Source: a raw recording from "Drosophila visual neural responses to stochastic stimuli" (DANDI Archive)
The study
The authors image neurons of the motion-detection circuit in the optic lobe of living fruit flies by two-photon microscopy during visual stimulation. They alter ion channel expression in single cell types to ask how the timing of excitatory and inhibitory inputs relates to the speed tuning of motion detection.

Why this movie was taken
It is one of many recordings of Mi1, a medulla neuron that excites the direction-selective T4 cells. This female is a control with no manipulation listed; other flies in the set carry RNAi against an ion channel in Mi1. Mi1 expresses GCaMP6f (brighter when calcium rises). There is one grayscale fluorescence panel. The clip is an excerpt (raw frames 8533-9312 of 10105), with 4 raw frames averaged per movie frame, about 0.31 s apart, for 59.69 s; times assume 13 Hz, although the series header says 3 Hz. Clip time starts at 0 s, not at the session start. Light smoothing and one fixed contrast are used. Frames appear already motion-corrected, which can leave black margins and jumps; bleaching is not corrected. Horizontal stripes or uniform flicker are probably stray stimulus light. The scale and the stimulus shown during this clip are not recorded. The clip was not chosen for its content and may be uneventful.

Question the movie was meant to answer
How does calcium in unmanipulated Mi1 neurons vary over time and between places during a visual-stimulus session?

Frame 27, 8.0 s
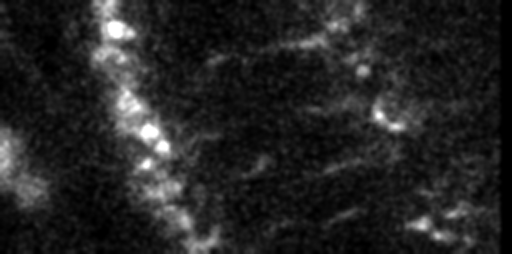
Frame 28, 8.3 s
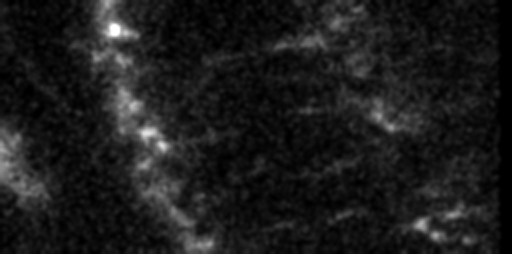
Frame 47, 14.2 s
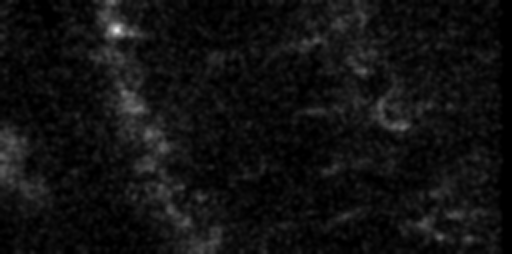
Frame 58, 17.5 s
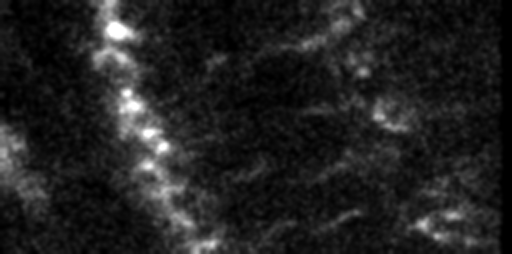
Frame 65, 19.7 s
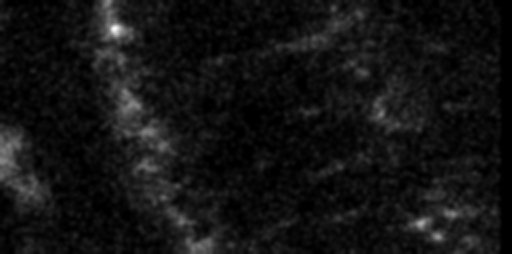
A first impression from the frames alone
Lower columns and far cluster enter each high state before the mid-layer, in the same order every cycle. Seen: at 6.8 s the patch and far cluster are already bright while the large arbor and pair are near their minimum. The same lead shows at 16.9, 26.8 and 37.2 s, and the notes record it at 46.2 and 56.3 s, by up to about 1 s. These sites also fade first, before the final mid-layer peak. Established: each Mi1 samples about one point of visual space, so columns can be driven at different times. Inference: the stimulus reaches columns in sequence, or some columns see a steady field while others see changing contrast. A second possibility is that Mi1 columns differ in gain or adaptation. A repeat of the order over six cycles is hard to get from random focal drift, though not from stimulus-locked movement.

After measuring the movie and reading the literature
Part of fly visual map switches first
In one fly watching visual stimuli, two of three sites named in the first reading, the lowest arbor and a far cluster, followed a ten-second rhythm about 0.8 seconds ahead of the middle of the row in six of six cycles; the cause was not tested.

The tests that would settle the cause, stimulus log, receptive-field maps and a calcium-independent channel, could not be run, and repetition in other flies was not testable. What follows is one fly and six cycles.

Mi1 neurons relay local brightening to the motion detectors, each from about one point of visual space (established). The first reader claimed that the lowest arbor, a far cluster and a left patch enter every high state before the mid-layer. Two of the three do.

Calcium cycles at 10.0 s. At this period the lowest arbor leads mid-layer by 0.82±0.06 s and the far cluster by 0.87±0.08 s, in six of six cycles, at both rise and fall. The patch has mixed signs and trails the far cluster in six of six. The order of ten automatic clusters is more consistent than chance (W 0.87).

Other measures are less clean. Unsmoothed half-level times show the two sites leading in five of six rises and four of five falls. Change-points give the lowest arbor a lead in only three of six rises, with three ties. Fast fluctuations are nearly simultaneous everywhere, with a small lower-site lead, so whole-trace lags are only 0.10-0.17 s. The stagger belongs to the slow envelope.

Is it a sweep? Phase lag falls off smoothly along the band, but unsmoothed rises at intermediate sites mostly tie with mid-layer. A fairer test on the slow part fits a mixture of mid and lowest traces as well as or better than one shifted trace, with one extra parameter. An early end group blended by overlap and scatter is favoured over a travelling wave.

Frame averaging (0.31 s) and raster delay (under 0.08 s) cannot make 0.8 s. In-plane shifts are about one enlarged pixel and weakly related to the signals. Axial movement locked to the stimulus is untested. The excerpt covers about 6 of some 78 cycles.

Position-dependent stimulus timing is the likeliest cause (about 65%, inferred): the lowest columns, and the far cluster that appears by eye to be their other layer, see the slow change first. Intrinsic column differences (15%) and axial movement (10%) remain.

None of five other movies shows a comparable order, but an injected 0.8 s gradient was also missed there, so these negatives say little. Four of five have a ~10 s period.

The source paper could not be opened. PMC13211874 drives Mi1 with 5 s ON/5 s OFF flashes, which resembles the cycle but not the order. Position-dependent drive of retinotopic cells is expected, so interest is low.

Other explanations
1. Smooth sweep of a moving edge or bar (~20%, included above). For: graded phase lag along the band. Against: ties in unsmoothed rises at y~190-220, flat upper band. 
2. Intrinsic differences in gain, adaptation or kinetics under a simultaneous stimulus (~15%). For: shared fast component; small fast lead at lower sites; late peaks stronger in mid and ring. Against: a lead of ~0.8 s at both rise and fall is long beside the ≤0.11 s fast offset. Thresholds and slow adaptation remain possible. 
3. Stimulus-locked axial movement, focus or stray light (~10%). Against: in-plane shift ~1 enlarged pixel, 3-11% of its variance at 0.1 Hz, |r|<0.2; background SD ~25 raw units against ~290 in mid arbor. Axial movement could not be tested. 
4. Unknown, including behaviour or arousal (~10%). 
5. Processing: averaging 4 raw frames limits timing to 0.31 s and raster delay is under 0.08 s; neither makes 0.8 s. Projection: none is recorded; single-plane overlap and scatter can turn a two-group step into an apparent gradient. Excerpt: about 6 of roughly 78 cycles, so persistence over the session is unknown. Saturation is 0.03% of pixels, and clipped peaks keep the sign. 
6. Chance within this clip: unlikely; generalisation beyond one fly is unknown.

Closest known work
Nearest opened: PMC13211874 (passages): Mi1 with GCaMP6f, two-photon, full-field 5 s ON/5 s OFF flashes give transient, plateau and return to baseline; lamina-to-medulla signals described as retinotopic. Same: cell, indicator, a 10 s cycle with ~5 s high. Differs: another laboratory; receptive fields aligned before averaging; passages read report no order between columns. Left as new: only an instance of unequal switch times at one end of an Mi1 field, in one fly, cause unknown. 
PMC8371135 (opened, passages): Tm9 receptive fields have measured positions and are aligned for averaging; supports position-dependent drive, not in Mi1, no onset order. 
PMC3466426 (opening only): blowfly medulla calcium responses to gratings. PMC6079023 (opening only): Mi1 calcium under L1 activation by optogenetics. Arenz 2017, Behnia 2014 and Strother 2017 are cited inside PMC13211874; not opened.

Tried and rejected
Whole-trace cross-correlation hides the slow lead. The first mixture-against-shift test was unfair and was replaced. Frozen-sequence test inconclusive (pairwise r 0.1-0.4 in the high state, about 0 in the low); high-passed autocorrelation of ~0.3 at 10 s may come from step edges. Positive control in the main movie: a synthetic 0.8 s lead was read as 0.69 s and zero lag as 0.07 s. The same kind of control failed in the other five movies. Harmonics other than 1 and 3 had little power. Two scripts stopped on errors; rerun in a check. Raw unaveraged frames, stimulus log and a calcium-independent channel were not available.

